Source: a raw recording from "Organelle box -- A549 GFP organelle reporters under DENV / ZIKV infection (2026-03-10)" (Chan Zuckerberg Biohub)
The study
Live A549 human lung adenocarcinoma cells, each well carrying one GFP-tagged organelle marker, were imaged in 3D every 6 hours on a spinning-disk confocal, in two uninfected wells, one Dengue-virus well and one Zika-virus well per marker.

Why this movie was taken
It is one uninfected control field (well A2) from a collection made to follow organelles with and without infection. With this marker there are 31 control, 16 Dengue and 16 Zika fields. Nobody chose this field for what it shows, and it may be uneventful. Left panel: GFP-tagged H2BC21, a chromatin marker, as the archive's maximum projection, which may not span the cells' whole depth; gamma 0.7, fixed contrast, brightest parts can saturate. Right panel: label-free phase of the same field, one plane, reconstructed from brightfield. No virus was added here. Scale 0.353 µm per pixel. There are only 4 frames, at 0, 6, 12 and 18 h after the first, so cells can move, divide or detach unseen between them. Bleaching, drift and focus are not corrected. Fields of one well may overlap and are not independent replicates.

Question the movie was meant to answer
Without virus, what do the number, position, shape and chromatin appearance of the nuclei, and the cells seen in phase, do over 18 h?

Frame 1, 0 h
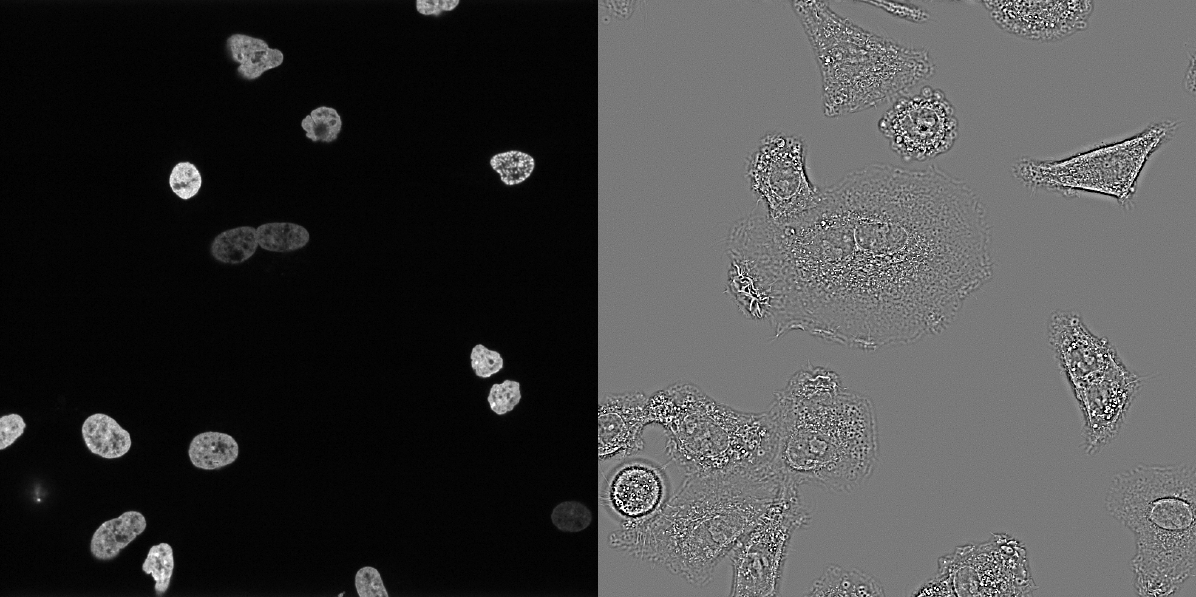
These are A549 lung adenocarcinoma cells, flat, adherent and motile, whose DNA is wrapped around histone octamers. GFP-tagged H2BC21 is built into those nucleosomes, so its signal reports where chromatin lies and how densely it is packed; phase adds the cell bodies. In a cycling cell, chromatin would be duplicated, condensed at mitosis and shared between daughters, about once a day in this line (doubling time 23.6 h in PMC7781920). With no virus added, the series asks how much nuclei change on their own over 18 h, the baseline for Dengue and Zika.

The population is sparse: cells cover roughly 40% of the substrate, leaving room for spreading and migration. About 16 nuclei are labelled, and none shows a clear metaphase plate or separating chromosomes, so most are probably in interphase. Their chromatin is mottled around dark, H2B-poor areas that are probably nucleoli. Several nuclei are lobed or indented, common in this aneuploid cancer line. One very large, thinly spread cell holds two dim, abutting nuclei, suggesting an earlier failed cytokinesis or a cell fusion. A smaller pair shares one elongated outline, either a binucleate cell or recently divided daughters. One smooth, spherical, refractile cell, tethered by fine fibres, has the form of a cell rounded up for mitosis. Only a faint speck of its H2B is visible, so its chromosomes may lie above the projected depth; weak expression or death would also fit. Near the top a second rounded cell, covered in surface blebs, keeps an interphase nucleus, so it is poorly spread rather than in mitosis.

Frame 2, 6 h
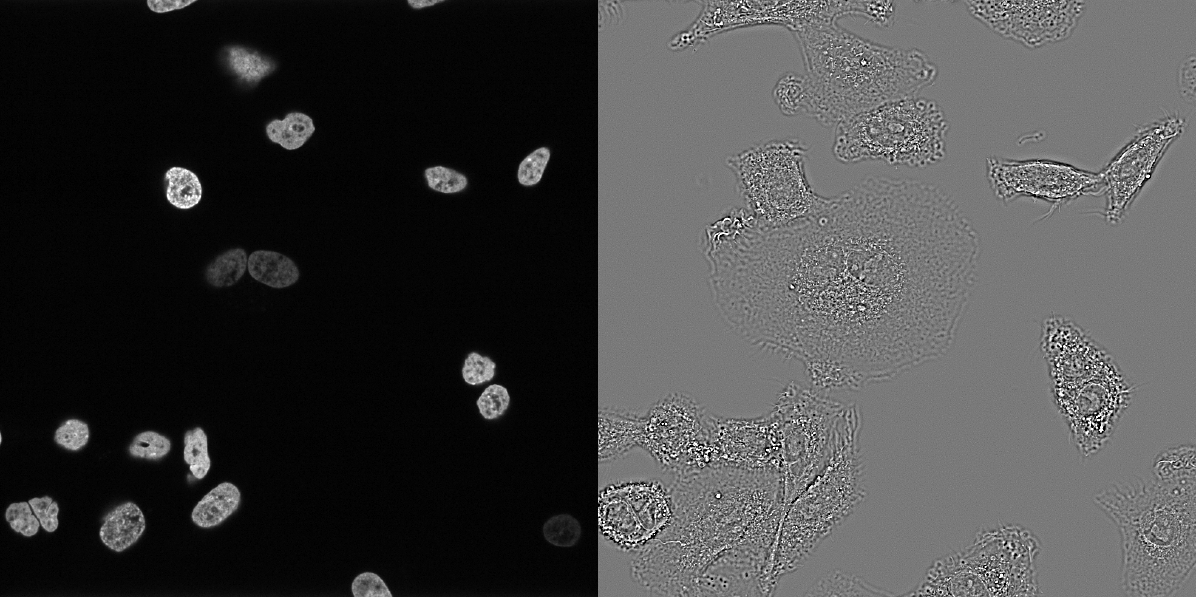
The population is cycling: labelled nuclei rise from about 16 to about 20, though cells crossing the field edge add to that. The clearest division is the isolated spindle-shaped cell, which has become two slender cells still touching at their tips, each with a smaller, smoother interphase nucleus. Its coarse, granular chromatin at 0 h may have been early condensation before mitosis; the division itself fell between frames.

The refractile cell has flattened and now holds two abutting, lobed nuclei with a boundary between them. It was probably mitotic at 0 h, with its chromosomes mostly outside the projected depth, and its nuclei have re-formed either in close daughters or after failed cytokinesis.

A third division probably took place in the lower cluster. The granule-filled cell there had one nucleus of about 230 µm² at 0 h; in its place are two granule-filled cells joined by a granular bridge, with nuclei of about 130 and 145 µm² that together carry nearly the same total H2B signal, as expected when one chromatin complement is shared out. The neighbouring large nuclei keep their sizes and appear only to have been carried along as their cells crawled.

The giant cell keeps its paired nuclei, and the smaller pair still shares one outline, favouring a binucleate cell. Near the top, the blebbing cell has flattened and spread, and its nucleus has broadened and become more indented. Cells now cover nearly half of the substrate.

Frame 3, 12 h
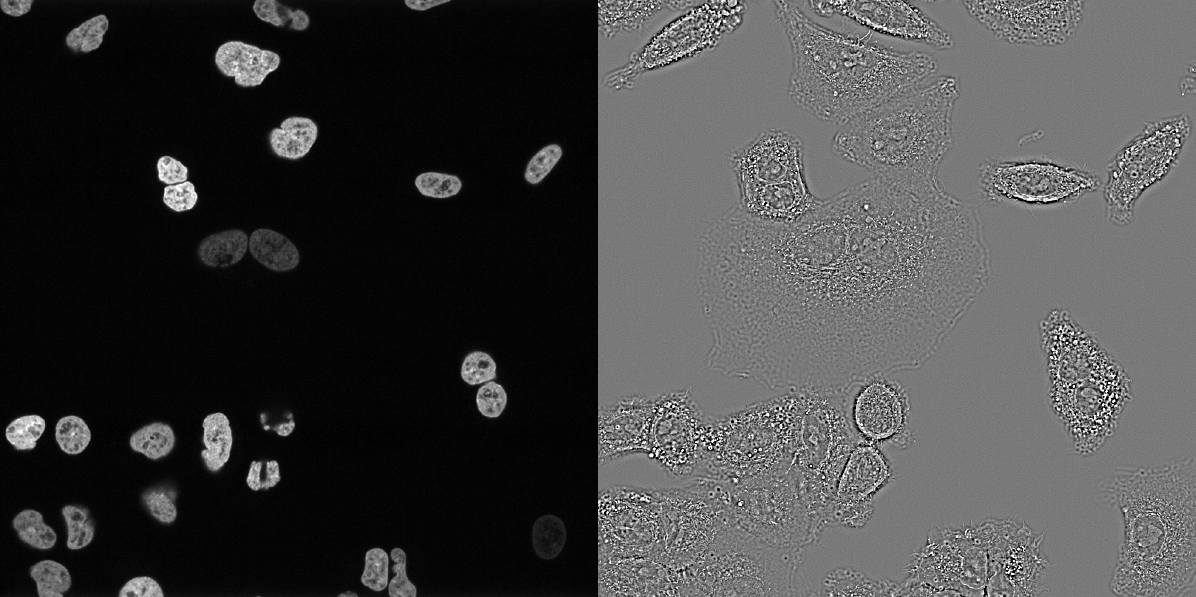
Division continues without virus, and this frame catches one near its end. Two small rounded cells now touch at the edge of the lower cluster. One holds a compact, U-shaped nucleus split by an H2B-free gap; the other shows only a crescent with scattered pieces. Such shapes fit late telophase or very early G1, when chromosomes are still decondensing around the old spindle pole, with part of the second nucleus probably outside the projected depth; fragmentation is less likely. A large oval nucleus nearby at 6 h is the probable parent.

Beside the giant cell, one bright, granular nucleus, which had enlarged by 6 h, has become two smaller abutting ones, so that nucleus probably divided too. At the lower edge, a nucleus partly cut off by the field has been replaced by two side by side with a sharp cell border between them, another possible division unless a neighbour moved in. Labelled nuclei now number about 28, partly through edge crossings, and cells cover more than half of the substrate.

The spindle-shaped daughters have parted, and the lobed pair from the refractile cell has moved apart, favouring separate daughters. The cell above the giant cell has spread thin and its nucleus has enlarged to about 225 µm² with more total H2B signal, as expected of a cell growing towards its next division, although flattening into the imaged depth would add to both. Both presumed binucleate cells keep their pairs, with no sign of mitosis.

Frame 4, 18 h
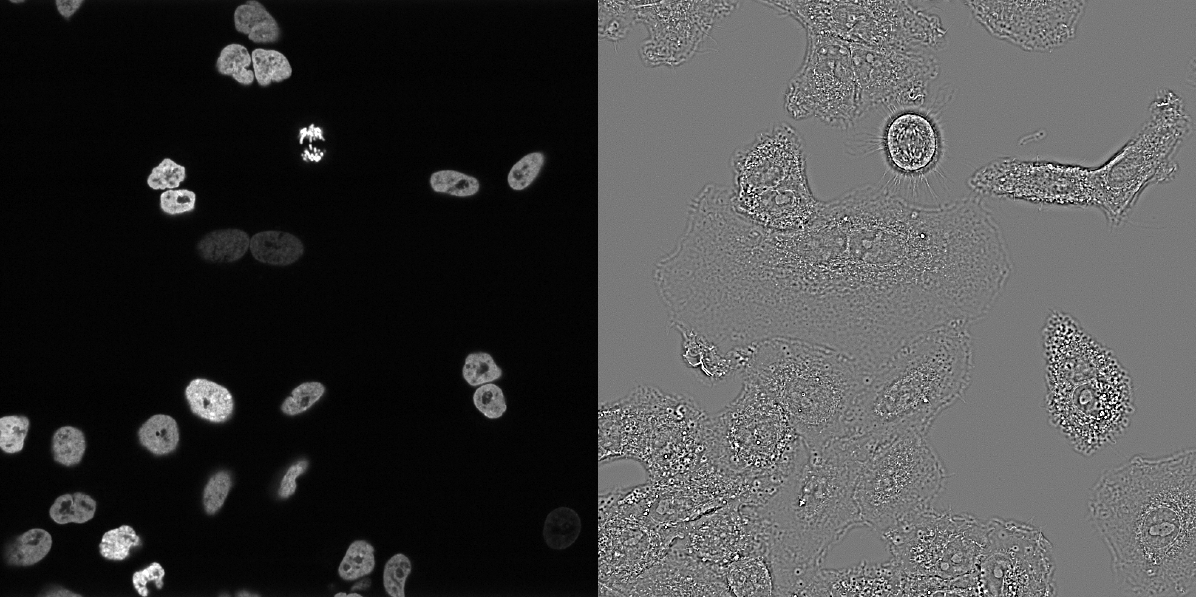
This frame catches anaphase directly. The spread cell above the giant cell, which had an indented interphase nucleus at 12 h, has rounded up on thin retraction fibres, and its H2B is packed into two bright sets of chromosomes whose centres are about 7 µm apart. No furrow is visible yet, so cytokinesis has probably not progressed far; bits between the sets could be trailing arms or lagging chromosomes.

The two rounded cells at the lower cluster have flattened, with smooth, decondensed nuclei now the likely occupants. That supports newborn daughters over fragmentation. At the top, one large lobed nucleus of about 290 µm² has become two of about 160 µm² each, sharing nearly the same total H2B signal, and phase shows a new line between them running on into the cytoplasm like a cell border. That favours another unseen division over lobes merely drifting apart. Two bright, irregular nuclei near the lower edge may also be daughters, of a bright nucleus cut off by that edge at 12 h.

Both presumed binucleate cells keep their pairs, and the pair beside the giant cell still abuts, so separation there is unproven. The spindle-shaped daughters have touched again, showing that motile cells re-form contacts. The labelled count stays near 28, because nuclei leaving over the edges offset new daughters, while cells have spread to cover nearly two-thirds of the substrate. Nuclei that did not divide look fainter and less mottled, more probably from bleaching or focus than from loss of chromatin. This uninfected baseline includes division, spreading and nuclear reshaping.

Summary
A549 cells grow attached to the substrate, crawling and cycling. GFP-H2BC21 follows chromatin as it condenses and is shared between daughters, while phase shows cells rounding for mitosis and spreading afterwards. At 0 h most of about 16 labelled nuclei looked interphase, and a smooth, refractile cell was probably mitotic. By 6 h that cell had flattened with two nuclei, the isolated spindle-shaped cell had become two, and a granule-filled cell in the lower cluster had probably divided as well. At 12 h two touching rounded cells with incompletely re-formed nuclei were probably finishing division, the bright nucleus beside the giant cell had become a pair, and a pair at the lower edge may have been another. At 18 h those rounded cells appeared to have spread, while the cell above the giant cell was in anaphase. The large lobed nucleus near the top had also become two with a border between them, probably by division. The giant cell and the smaller presumed binucleate cell kept paired nuclei throughout. Cells spread steadily, from about 40% to nearly two-thirds of the substrate.

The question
This movie answers it partly. Labelled nuclei rose from about 16 to 20 and then about 28, and stayed near 28 at 18 h, through division and edge crossings in both directions that I cannot separate fully. The 18 h anaphase is direct evidence of mitosis; the spindle-shaped cell (0 to 6 h) is the clearest completed division, the granule-filled cell (0 to 6 h) is well supported by two half-sized nuclei sharing the parent's H2B signal, and the 12 h pair is probably another. Nuclei moved with their cells, most visibly in the lower cluster, and several changed outline between oval, indented and lobed. Interphase chromatin stayed mottled around probable nucleoli, condensing strongly in anaphase; a late general dimming and softening in undivided nuclei is probably bleaching or focus. I saw no clear death. Six-hour gaps, one small field and limited projection depth prevent reliable rates or complete lineages.

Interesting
First, bits of H2B lie between the separating chromosome sets at 18 h, and the 12 h crescent has scattered pieces. These could be lagging chromosomes, a route to aneuploidy, but trailing arms or missing depth could explain them. My confidence is low. Full-depth imaging every few minutes with a centromere marker, then scoring micronuclei, would test it.

Second, the giant cell's paired nuclei and a lone nucleus in another broad, flat cell at lower right stay dim and undivided. They may be senescent cells outside the cycle. However, in another control field of the same well, one similarly dim nucleus in a flat cell became two dim nuclei in separate cells by 6 h, so dimness alone does not mark an arrested cell; low reporter expression is as likely. The signal cannot measure ploidy, and 18 h is too short to prove arrest. Confidence is low; DNA content, EdU, p21 and longer tracking would help.

Third, the smaller binucleate cell fills with refractile granules as it spreads, from about 1,100 to 1,400 µm² over 18 h. Its texture rises step by step while that of the other cells does not, so a field-wide focus change is a poor explanation, though local flattening could bring more granules into the plane. They could be lipid droplets, lysosomes or lamellar bodies, since A549 cells resemble alveolar type II cells. Confidence is moderate for the increase and low for identity; lipid and lysosome dyes with phase stacks would test it.

